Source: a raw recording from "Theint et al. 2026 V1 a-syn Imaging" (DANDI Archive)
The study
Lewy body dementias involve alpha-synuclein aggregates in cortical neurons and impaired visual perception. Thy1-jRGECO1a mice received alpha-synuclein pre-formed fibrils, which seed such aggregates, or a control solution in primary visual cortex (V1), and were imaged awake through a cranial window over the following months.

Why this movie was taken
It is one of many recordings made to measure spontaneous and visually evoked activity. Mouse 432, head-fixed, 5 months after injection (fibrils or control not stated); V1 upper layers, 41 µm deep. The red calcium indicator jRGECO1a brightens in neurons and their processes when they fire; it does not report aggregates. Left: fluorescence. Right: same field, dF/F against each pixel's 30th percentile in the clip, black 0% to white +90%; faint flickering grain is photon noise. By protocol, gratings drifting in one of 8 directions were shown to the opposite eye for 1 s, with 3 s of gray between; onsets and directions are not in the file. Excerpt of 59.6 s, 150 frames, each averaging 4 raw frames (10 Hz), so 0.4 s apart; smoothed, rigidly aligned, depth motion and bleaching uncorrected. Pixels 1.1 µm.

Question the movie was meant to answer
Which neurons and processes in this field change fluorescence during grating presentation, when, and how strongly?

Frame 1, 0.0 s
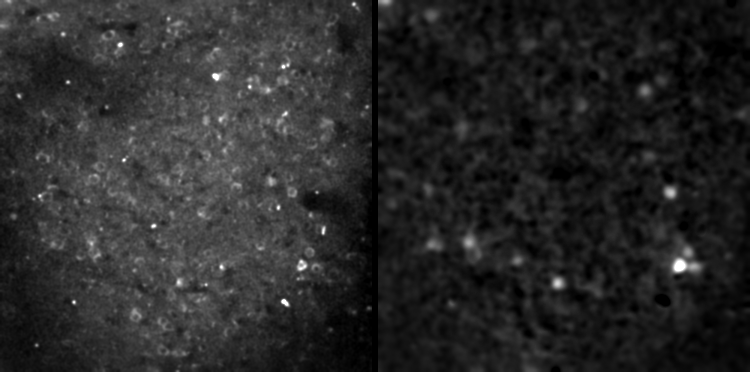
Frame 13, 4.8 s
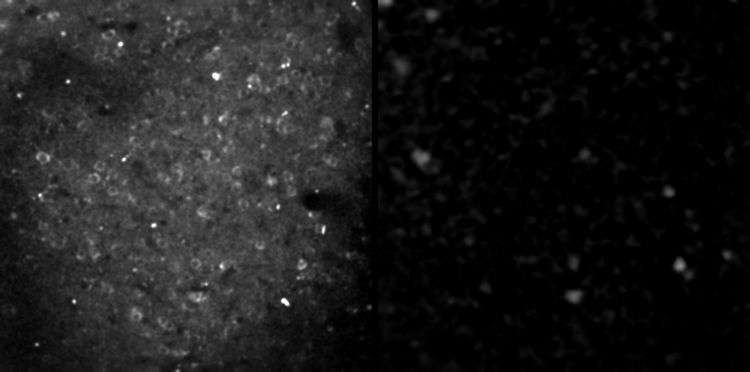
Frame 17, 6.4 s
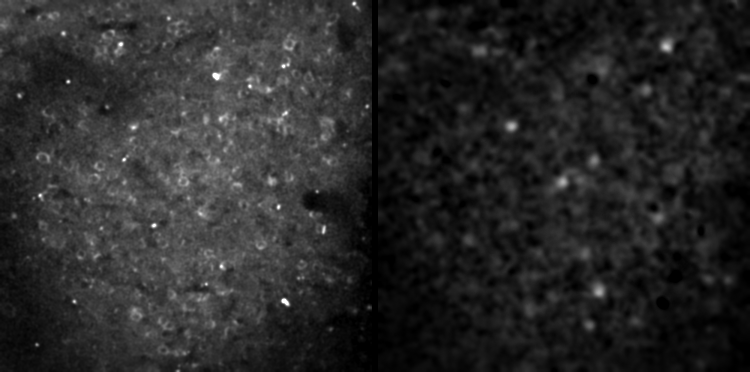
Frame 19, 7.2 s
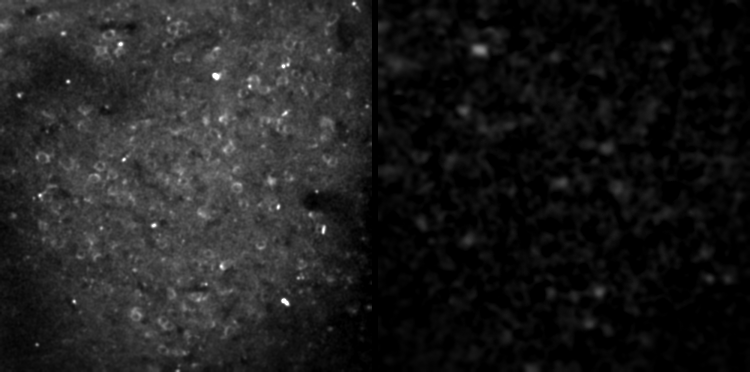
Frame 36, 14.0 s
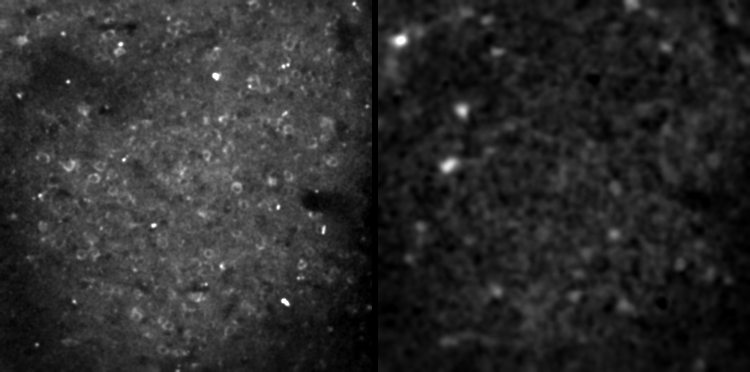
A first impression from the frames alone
The pair keeps far tighter 4 s timing than the broad neuropil lifts, so the pair may be the stimulus-locked phase. Seen: by the times in the notes, the pair starts at 0.0, 4.0, 8.0, 12.0, 16.4, 20.0, 24.0, 28.0, 32.0, 36.0, 40.0, 44.4, 48.4, 52.0 and 56.4 s, within about one 0.4 s frame of a 4 s grid. The lifts fall near 2, 6.4, 10.8, 14, 19.2, 23.2, 26.8, 30.4, 34, 39.2, 43.2, 48, 51.2, 54 and 58.4 s, so their place in the cycle wanders by more than 1 s. Inference: the sparse pair may follow the sharp stimulus edge (grating onset or offset), while the large shared lift may be a later, more variable network or arousal response, perhaps in the gray period. This reverses the easy reading that the biggest event is the grating response. Caveat: these are pair onsets against mostly lift peaks, judged by eye at 0.4 s spacing.

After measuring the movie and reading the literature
Sharp cells and broad lift share one cycle
A few cells fire punctually once in each 4-second stimulus cycle while the whole field brightens more loosely about 2 seconds away in the same cycle; both follow the cycle, and without the stimulus log neither can be named as the response to the grating.

Whether the grating drives the sharp pair or the broad lift cannot be settled here: the file holds no onsets, and the record no stimulus log. What can be tested is timing.

The first reader was right that the pair is punctual. Measured alike at half rise, pair onsets scatter by 0.13 s and neuropil onsets by 0.29 s. For the neuropil mean this proves little: a fixed-latency lift added to spontaneous neuropil of the same mouse scatters by 0.35 s. Individual cells are a fairer test. Among events of at least 30%, 6 pair-phase cells have median scatter 0.19 s and 11 lift-phase cells 0.40 s, with slight overlap. This went against my earlier view that contrast explains everything, and supports the reader's idea of a looser response.

The lift is nevertheless tied to the cycle. Its best period is exactly 4.0 s, its lock exceeds surrogates and is absent in the black-screen movie, and it rises above the preceding trough in 15 of 15 cycles. The claimed wander of more than 1 s came from comparing onsets with peaks of a 2.4 s plateau.

For the pair as grating onset: its response lasts about 1 s, like the grating, while the lift lasts 2.4 s against 0.9-1.1 s in 3 of 4 other grating movies. Neuropil falls after the pair's time in 13 of 14 cycles. Mouse 698 shows a similar broad lift and dip. Against: 58 of 79 locked cells share the lift's phase and only 15 the pair's; in the same mouse at 73 um neuropil rises with the cells; and the lift's phase from recording start is nearer that of two other mice. An ordinary offset response is awkward, since the pair follows the lift by about 2 s. I put 55% on pair as onset, 35% on lift as onset.

Could processing have produced it? Averaging four raw frames adds at most 0.12 s of scatter, equally to both, and means the pair's 0.13 s is near the floor. The dF/F panel clips the brightest peaks, but left-panel traces give the pair 0.15-0.17 s. The excerpt has only 15 cycles. Light leak is unlikely as the main source, though a small additive part remains.

The nearest paper opened, PMC6510533, shows that ongoing activity adds to visual responses and drives their variability. What is left is two phases about 2 s apart in one field. Direction-dependent latency, arousal and suppression by the grating remain untested.

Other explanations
1. Pair = grating onset; lift = gray-period activity cut by the next grating (about 55%).
FOR: mean pair rise to fall is 0.98 s (cycle-average half-width 1.23 s), close to a 1 s grating. Lift half-width is 2.39 s, against 0.9-1.1 s in 3 of 4 other grating movies. Neuropil falls after the pair in 13 of 14 cycles. Mouse 698 has a similar dip while reliable cells fire.
AGAINST: 58 of 79 locked cells are in the lift phase. In the same mouse at 73 um, neuropil rises with the cells.

2. Lift = grating onset; pair = offset or late response (about 35%).
FOR: cell majority; many strong lift cells respond on only some cycles, as tuned cells would, but tuning was not testable. Its phase from recording start (0.7 s) is near mice 408 and 595 (0.3-0.4 s); the pair's is 2.6 s.
AGAINST: the pair follows the lift by 1.9-2.1 s, about 1 s too late for offset of a 1 s grating, and lift onset does not predict the next pair onset (r -0.13). The same mouse at 73 um responds at 1.8 s from start, so the trigger phase is not fixed.

3. Jitter difference wholly due to signal contrast (about 25%; it concerns jitter, not phase).
FOR: it suffices for the neuropil mean.
AGAINST: contrast-matched cells differ. In 15 of 15 strong lift cells SD exceeded that of the pair waveform in their own residual noise (median 0.45 against 0.36 s), though that residual contains their jitter.

4. Rhythm not locked to the cycle (under 5%): 4.0 s lock, absent in the spontaneous movie.

5. Light leak or depth motion (under 10%): the lift scales with brightness (0.54 units per 1% at mean 45, 1.59 at 177), but darkest areas change relatively more, so a small additive part remains; bright puncta change 2-5%.

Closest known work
PMC6510533 (opened in part), nearest: ongoing bilateral activity adds to visual responses in mouse cortex and explains up to 60% of trial-by-trial variance. Same: evoked signal on shared background. Differs: widefield, no two-phase cells, no onset jitter.
PMC5519560 (opened in part): V1 neuropil responds to gratings more reliably than nearby cells. Same: field-wide neuropil response. Differs: here a few cells are timed more sharply than neuropil.
PMC4537103 (opened in part): late rebound after brief grating flashes. Same: a second late phase. Differs: not evident for flashes longer than 200 ms.
PMC6181368 (opened in part): Thy1-jRGECO1a half-decay is 110-180 ms, so decay alone should not stretch 1 s to 2.4 s.
PMC7092962 (opened in part): weaker grating responses in superficial layer 2/3; no two phases reported.
Left as new: in one field, a sharp minority phase and a broad lift about 2 s apart, with neuropil falling as the minority fires.

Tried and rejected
My first report held that signal contrast explains the jitter difference. The contrast-matched cell test came out against that, so the claim now covers only the neuropil mean. Recording-start phase as a common clock was rejected: 1.8 s in the same mouse at 73 um, 0.3-0.4 s in mice 408 and 595. Trial-pattern matching to find the direction-carrying phase was uninformative: z 12-17 in the spontaneous movie. Global neuropil regression made artificial opposite-phase cells, replaced by annulus subtraction. The first background control was circular and was repeated with the spontaneous movie.

